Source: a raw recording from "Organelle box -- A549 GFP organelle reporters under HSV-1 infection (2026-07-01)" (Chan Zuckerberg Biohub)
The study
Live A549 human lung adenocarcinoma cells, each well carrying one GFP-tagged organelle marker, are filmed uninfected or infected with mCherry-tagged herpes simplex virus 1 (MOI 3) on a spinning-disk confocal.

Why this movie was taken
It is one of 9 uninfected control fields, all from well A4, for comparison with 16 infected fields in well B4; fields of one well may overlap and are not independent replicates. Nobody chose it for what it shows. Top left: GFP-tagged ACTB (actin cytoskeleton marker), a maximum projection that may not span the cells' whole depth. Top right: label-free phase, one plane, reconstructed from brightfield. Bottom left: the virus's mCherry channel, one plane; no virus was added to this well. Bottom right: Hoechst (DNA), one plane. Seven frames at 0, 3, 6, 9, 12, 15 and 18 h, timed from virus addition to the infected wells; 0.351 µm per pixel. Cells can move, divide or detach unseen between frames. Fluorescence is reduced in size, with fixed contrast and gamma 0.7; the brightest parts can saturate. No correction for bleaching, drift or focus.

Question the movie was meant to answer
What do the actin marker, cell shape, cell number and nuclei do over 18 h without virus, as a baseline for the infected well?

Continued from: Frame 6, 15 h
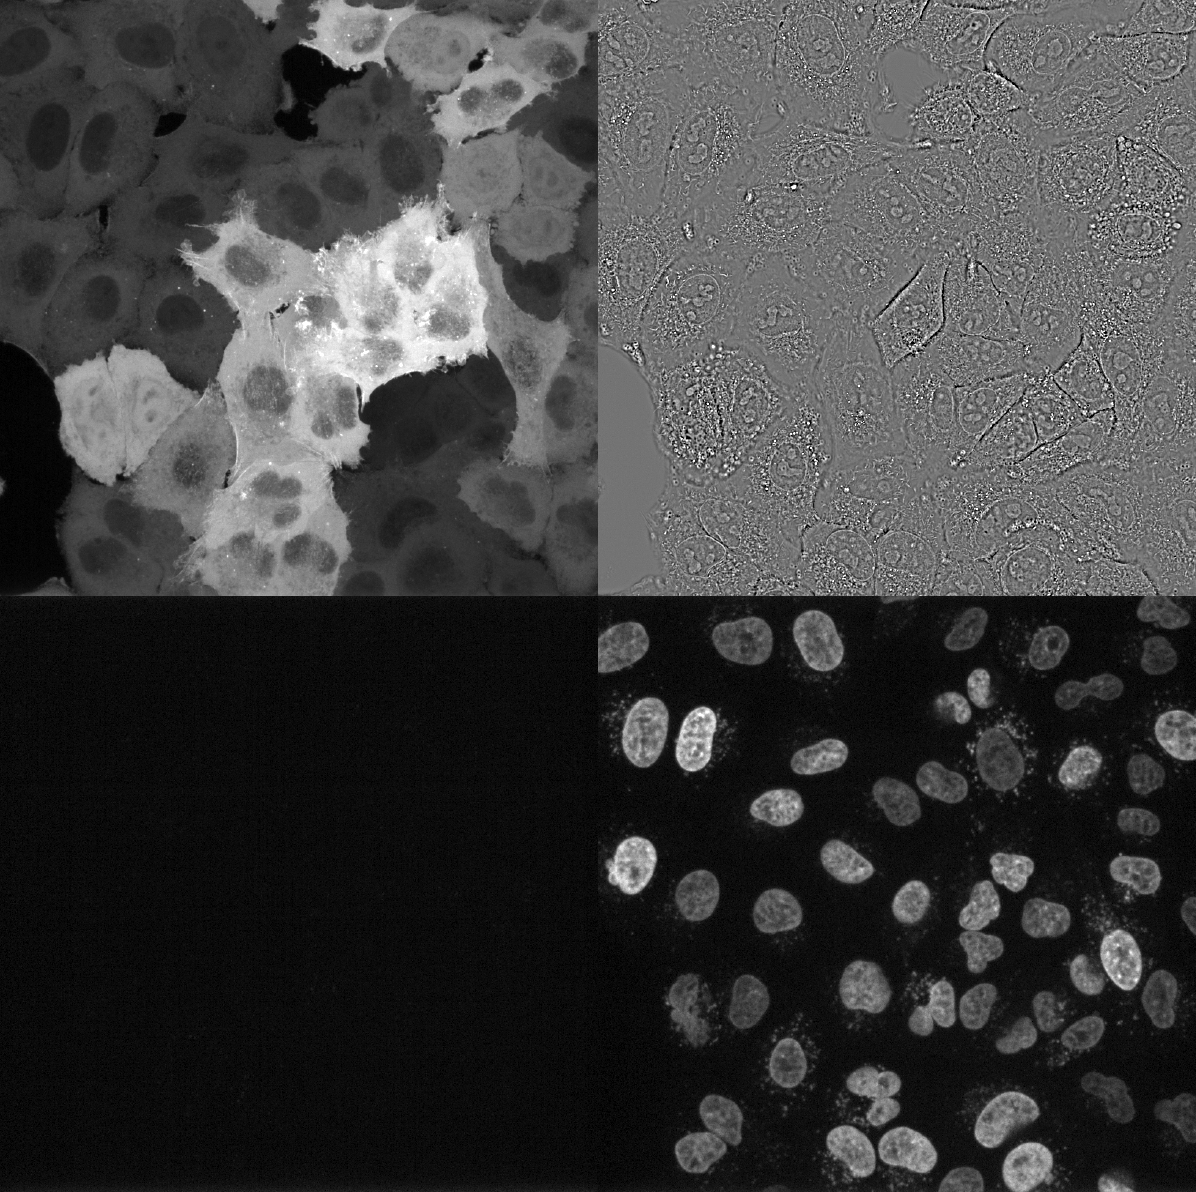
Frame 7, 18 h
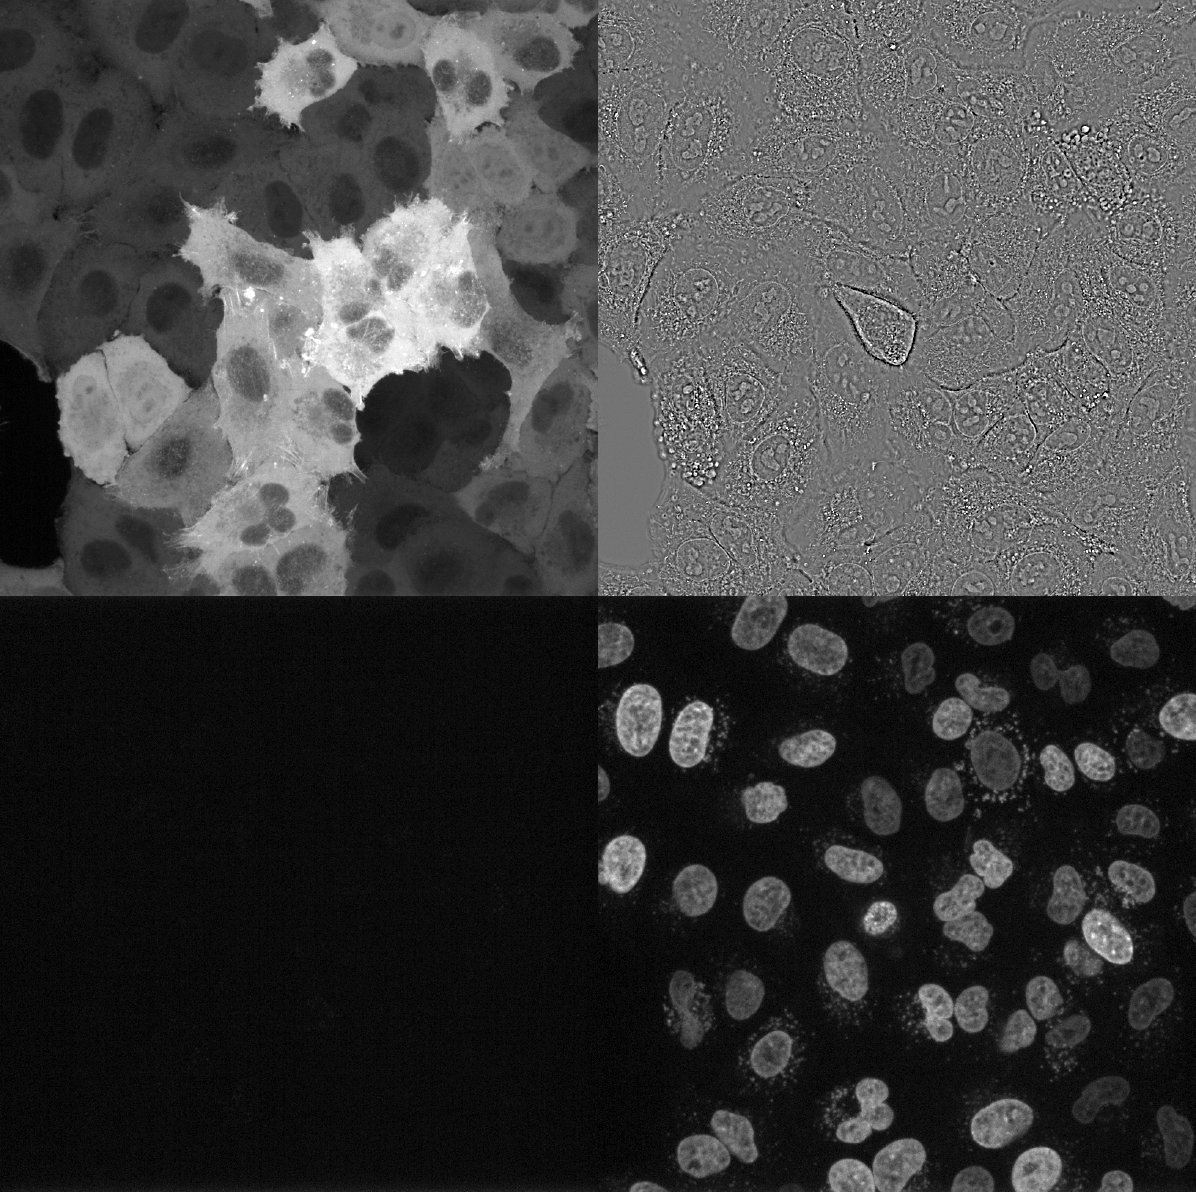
Division continues as the sheet finishes closing its upper gap. A GFP-bright cell has crawled into that space, still fringed with spikes. The compact pair below has flattened and its nuclei have filled out, one round and one sharply bent, supporting their recent division. Near the right side, another GFP-positive cell has very probably divided, since two similar oval nuclei replace its single one.

Just left of the brightest cluster, a compact, sharply outlined cell has changed from a diamond to a teardrop. It has stayed small, at roughly 350–450 µm², since 9 h, so it is probably a poorly spread, crawling cell. Its nucleus is smaller and coarser than at 15 h, but was equally small at 12 h with a similar DNA signal, so neither death nor mitotic entry is shown. One daughter of the gap cell now has a crumpled nucleus. Mitotic entry so soon after division is unlikely, so mechanical distortion by its neighbours is a better guess.

The dumbbell's lobes still share a thin neck without the cell dividing, and the brightest cluster keeps its four nuclei. With mCherry still dark, the baseline is crowding, uneven marker brightness, transient rounding and irregular nuclei, so these alone cannot indicate infection.

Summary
These A549 cells build actin-rich fronts, ruffles and spikes, pull in their rear processes and loosen adhesion to divide, so a patchy sheet becomes nearly confluent: cover rises from about 75% to 97% of the field. At 0 h they bordered open substrate, with GFP-ACTB varying widely between cells. By 3 h they were spreading into the gaps, and by 6 h a dim cell held a broad, actin-edged front at the upper gap. The brightest pair of cells left a long tail at 6 h and shortened it by 9 h, probably through rear release and contraction.

Division, mostly inferred between frames, supplied more cells: two probable divisions by 3 h, condensed daughter chromatin at 6 h, several new pairs at 9 h, and a metaphase-like and an anaphase-like cell at 12 h. Both had become pairs of daughters by 15 h, when the brightest two cells had probably become four. By 18 h the upper gap was closed, though open substrate remained at the left edge. One small, sharply outlined cell stayed compact from 9 to 18 h without dividing or visibly dying.

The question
This movie answers the question partly. Without virus, nuclear profiles rise by eye from about 40 to nearly 60 (0 and 18 h), although cells crossing the edge contribute. GFP-ACTB stays mostly diffuse, with spikes, puncta and lasting cell-to-cell differences that apparent daughters share (all frames). Cells flatten into gaps (3–18 h), and rounding, compaction and blebbing accompany division (6–15 h), though a cell can also stay compact for hours. Nuclei are often bent, lobed or small, and many regain ovals (3–9 h). Hoechst brightness per nucleus falls by nearly half over 18 h, here and in two other control fields, so dimming alone is not a viral effect. mCherry stays dark throughout.

The 3 h interval hides most mitoses. Uncorrected brightness cannot measure actin or DNA, and one field cannot set rates or show differences from infection.

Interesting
1. Neighbouring groups at the lower left and upper right keep nuclear GFP at about 0.8–1.1 of cytoplasmic levels from 0 to 18 h, against 0.5–0.7 in other sampled cells, and apparent daughters on the right share this at 15 and 18 h. This could be a clonal difference in actin import or export, or cleaved GFP. The persistence is fairly sure; the nuclear location less so, because the projection can overlay cytoplasm. Confocal stacks, GFP immunoblots of sorted clones and exportin-6 perturbation would test it.

2. Nuclear lobing has two behaviours: many nuclei become oval, including a three-lobed one in the bright cluster by 3–6 h, while two probable sister nuclei there are lobed from 3 h, after an inferred division, to 18 h. Cytoskeletal force may cause the first and faulty chromosome segregation or nuclear reassembly the second. I am moderately sure. Faster 3D imaging with lamin and DNA-content labels, plus actomyosin or microtubule inhibition, would separate them.

3. Perinuclear Hoechst specks rise from about six to nine per nucleus (0–18 h, with a dip at 3 h), even as nuclei dim. Two other control fields also rise overall; one infected field does not. They could be lysosomal dye, mitochondrial DNA or mycoplasma. I am fairly sure of the trend, not its cause, and focus could contribute. Lysosome and mitochondrial co-labelling, unstained-until-endpoint wells and mycoplasma PCR would help.

